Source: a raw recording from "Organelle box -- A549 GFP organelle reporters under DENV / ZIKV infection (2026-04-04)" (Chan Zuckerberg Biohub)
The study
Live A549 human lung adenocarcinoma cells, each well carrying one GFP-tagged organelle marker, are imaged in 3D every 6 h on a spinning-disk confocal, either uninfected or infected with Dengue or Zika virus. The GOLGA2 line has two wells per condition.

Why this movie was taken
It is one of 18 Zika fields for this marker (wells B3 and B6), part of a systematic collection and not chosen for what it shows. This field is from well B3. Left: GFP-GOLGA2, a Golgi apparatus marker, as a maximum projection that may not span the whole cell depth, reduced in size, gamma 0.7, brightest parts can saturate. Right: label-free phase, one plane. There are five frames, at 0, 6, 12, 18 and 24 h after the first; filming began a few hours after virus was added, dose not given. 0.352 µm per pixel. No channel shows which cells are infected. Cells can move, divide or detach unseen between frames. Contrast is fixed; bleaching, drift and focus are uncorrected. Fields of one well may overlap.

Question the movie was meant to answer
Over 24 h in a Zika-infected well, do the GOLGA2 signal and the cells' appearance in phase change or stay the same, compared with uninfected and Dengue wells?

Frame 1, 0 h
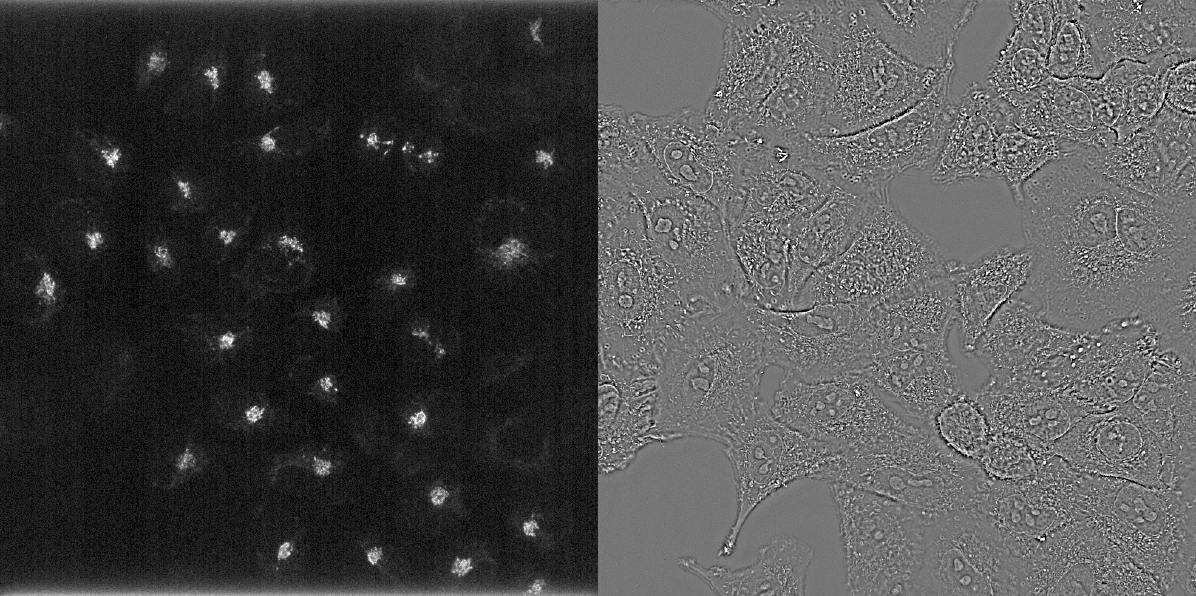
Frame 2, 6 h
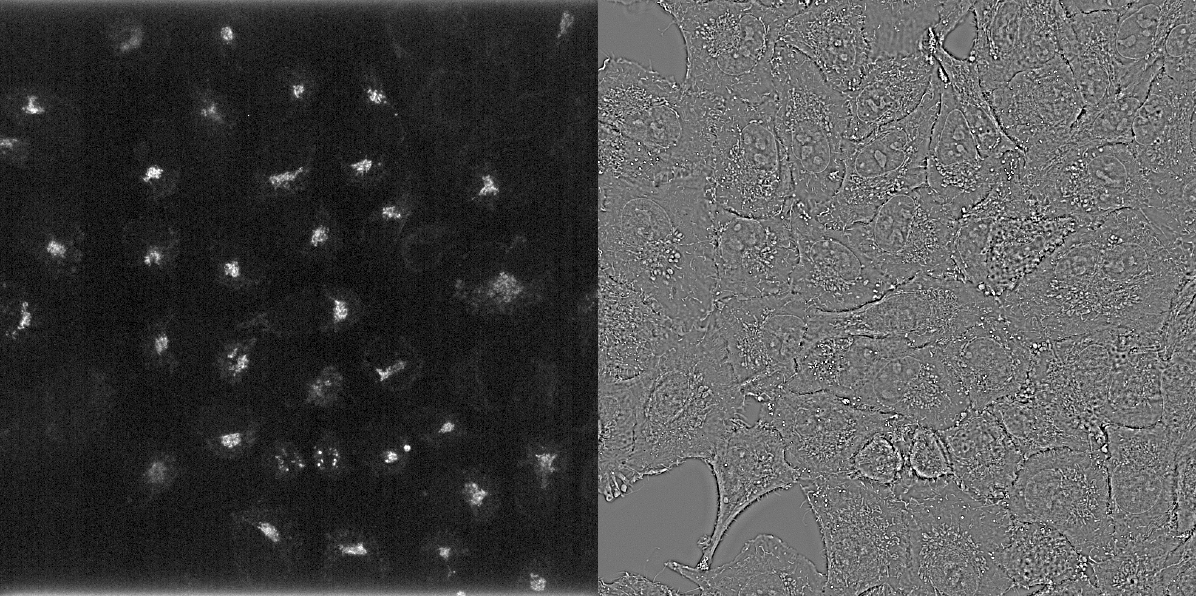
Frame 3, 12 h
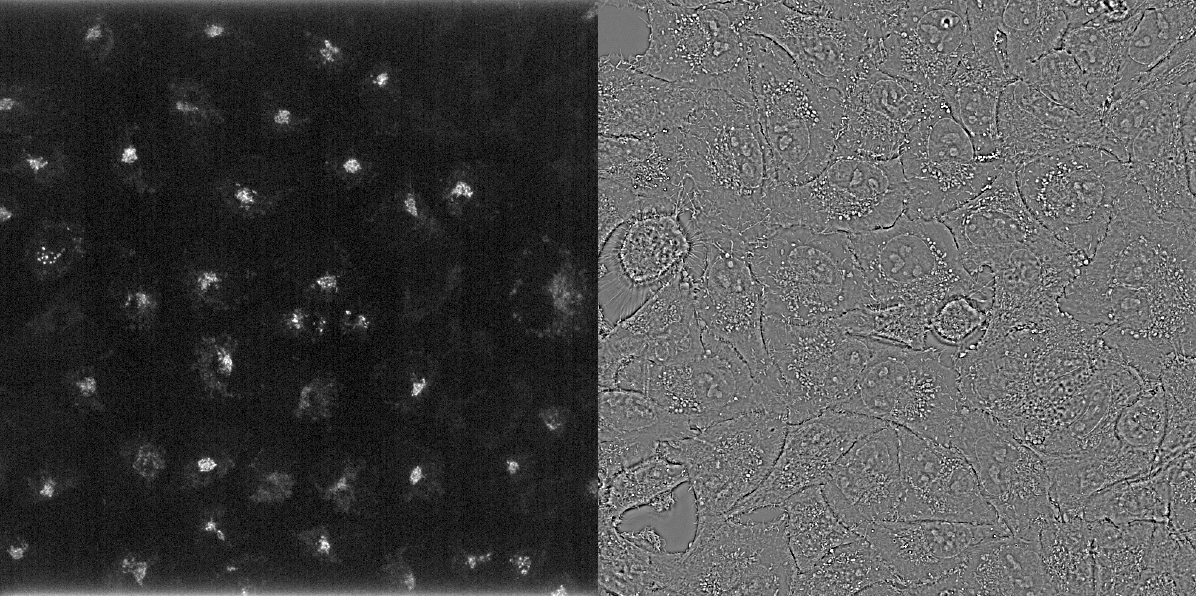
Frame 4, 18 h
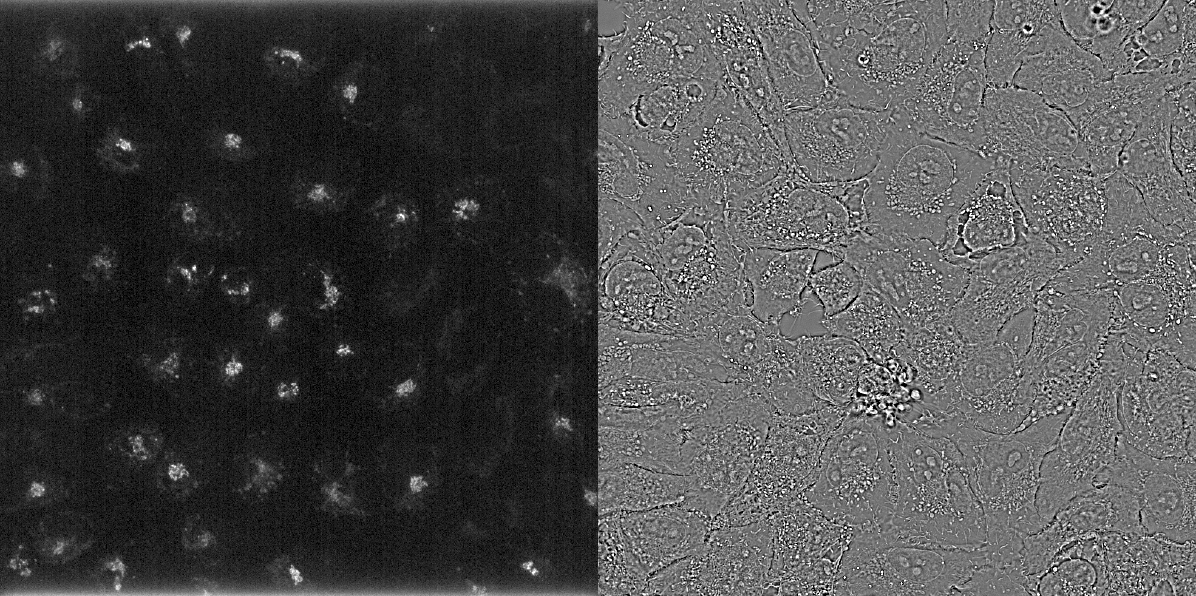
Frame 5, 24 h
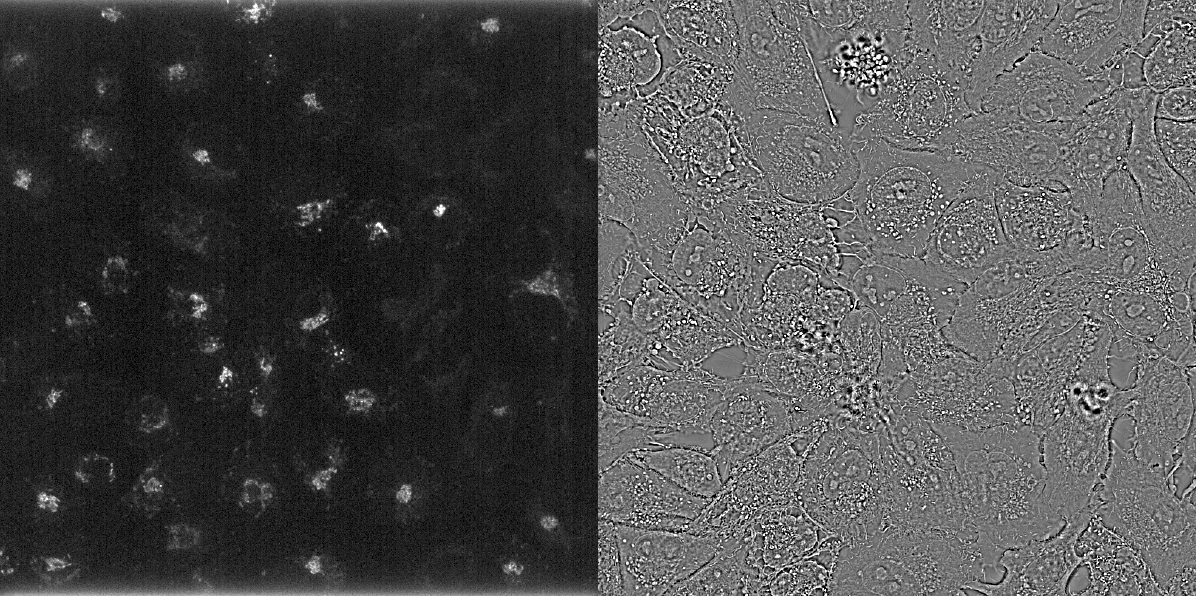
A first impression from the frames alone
GOLGA2 opens into loops, some enclosing granule-rich cytoplasm beside the nucleus. Seen: net-like, dim Golgi at 12 h are joined by open rings or loops at 18-24 h in flat cells. In the clearest cases the loop surrounds granular cytoplasm, not the nucleus. Established: Zika can build a perinuclear ER factory with Golgi around it in other cells. Inference: the loop may be cis-Golgi pushed around such a compartment. Alternatives are cell spreading, recent division, a centrosome-centred ring seen from above, or projection. One similar ring in an uninfected field means shape alone is not diagnostic.

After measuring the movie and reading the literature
Golgi opens into rings in Zika-treated wells
After 24 h of filming, 21 of 125 Golgi objects in three fields of two Zika-treated wells were open rings or arcs, against 1 of 93 in two fields of one uninfected well; a Dengue field showed some too, and no marker shows which cells were infected or what the rings contain.

What would settle the finding, viral antigen with ER and centrosome stains in 3D, is missing. What follows is about shape and how often it occurs.

The Golgi of an A549 cell is normally one bright patch beside the nucleus. In this Zika-treated field the patches are mostly compact at 0 h. Some dim nets appear by 12 h, and at 24 h 7 of 38 Golgi objects are open rings or arcs, five of them clear, about 3-4.6 µm in radius. The observation is real.

It goes with virus treatment. In shuffled scoring at 24 h, open rings make up 21 of 125 objects in three Zika fields from two wells and 1 of 93 in two fields of one uninfected well. A stricter automatic detector ends at 0.34-0.47 hits per object in Zika fields and 0.02-0.07 in uninfected ones. Dimming uninfected images lowers hits, so fading does not explain the excess. Projection could flatten a shell, or Golgi over a nucleus, into a ring; the 3D form is not shown.

Some results go against a simple Zika story. Dengue climbs to 0.28 in the strict detector, though shuffled scoring gave 2 of 36, and the difference from Zika is not significant. One uninfected field reached 0.18 at 12 h, so an early Zika excess is unsure. The looser detector scored uninfected fields highest at 0 h. I had seen unshuffled pictures before scoring, and objects are not independent.

The first reader's interpretation is partly supported. The two best rings lie beside a visible nucleus, around granular cytoplasm; in the other three clear ones the nucleus is not resolved. Granules inside the ring mark nothing special, since Golgi centres of any shape in that frame are equally textured. One uninfected cell has an equally clear ring.

The likeliest explanation is known biology. In fixed Zika-infected SNB19 cells GM130, which is GOLGA2, moves to the surface and/or core of a toroidal viroplasm (PMC8699624; repeated by the same group). In A549 cells Zika replication vesicles gather at the microtubule-organising centre. Golgi opening around that site would follow (inference, about 60%). The main rival is general Golgi dispersal under flavivirus stress, which the nets, puncta and Dengue rise also fit.

The record has no paper. I found no live A549 account of Golgi ring opening, so what is new is the cell line and the coarse live time course: a new case of a known kind.

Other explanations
1. General Golgi loosening from flavivirus Golgi or ER stress, rings being chance shapes of a dispersed ribbon (about 27%). For: GM130 dispersal with Dengue and Zika is reported; nets, arcs and puncta coexist here; Dengue rises too. Against: several smooth rings with empty centres.
2. Ordinary centrosome-centred ring seen from above, or spreading (about 5%). For: one clear uninfected ring. Against: 1 of 93 uninfected objects at 24 h, in fields of similar or higher object count.
3. Division or death (about 3%). Rounded cells show beaded Golgi, but such tiles were left out by phase and the clear main rings are in flat cells.
4. Dimming, noise or projection (about 3%). Simulated dimming lowers hits. Projection can turn a shell, or Golgi above and beside a nucleus, into a flat ring, so ring shape in 3D is not shown.
5. Well or plate effect other than virus (about 2% alone, not excluded). Two Zika wells agree, but only one uninfected and one Dengue well were opened.

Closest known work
Nearest: PMC8699624 (opened at passages): Zika in SNB19 glioma cells, fixed at 24 h. GM130 Golgi goes from a single contiguous unit to a more dispersed structure on the surface and/or at the core of a toroidal viroplasm, in 100% of infected cells with mature viroplasms. Same: virus, protein, approximate time, Golgi around a compartment. Left as new here: living A549 cells, GFP-GOLGA2, a coarse 6 h time course with Dengue and uninfected fields; without their viral marker.
PMC13517270 (opened at passages): same group; Zika or NS3 alone moves GM130 Golgi to the compartment surface and less often the core, fixed SNB-19, Golgi pattern quantified for NS3.
PMC13288479 (opened at passages): Zika and West Nile in A549; replication vesicles cluster at the MTOC on one side of the nucleus in a vimentin cage. No Golgi result in the passages returned.
PMC8648732 (opened at passages): Dengue and Zika expand or disperse GM130 in BHK-21, Vero E6 and mosquito cells; no rings described in the passages read.
PMC10754076 (opened at passages): live imaging of flavivirus perinuclear ER compartments; no Golgi result in the passages returned.
PMC8435300 (abstract only): Golgi barely visible by EM in Zika-infected glioblastoma cells.
Captions of PMC8699624 Fig 3g' and PMC13517270 Fig 2D suggest the same arrangement; figures not seen.

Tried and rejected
Dim-signal artefact: dimming uninfected 18 and 24 h frames to 0.5-0.8 with added noise lowered hits, 12 to 3-9 and 9-10 to 5-8. Field-density effect: uninfected fields reach equal or higher object counts without the final rise. Granule-rich lumen as a distinguishing feature: rejected. Zika specificity: not supported once a stricter detector was run on Dengue. Pinhole Golgi scored apart, not Zika-enriched. A mis-centred crop sheet was replaced by a check. Two plotting runs failed and were repeated. Not run: shuffled scoring of 6, 12 and 18 h; well B1; a second Dengue well.

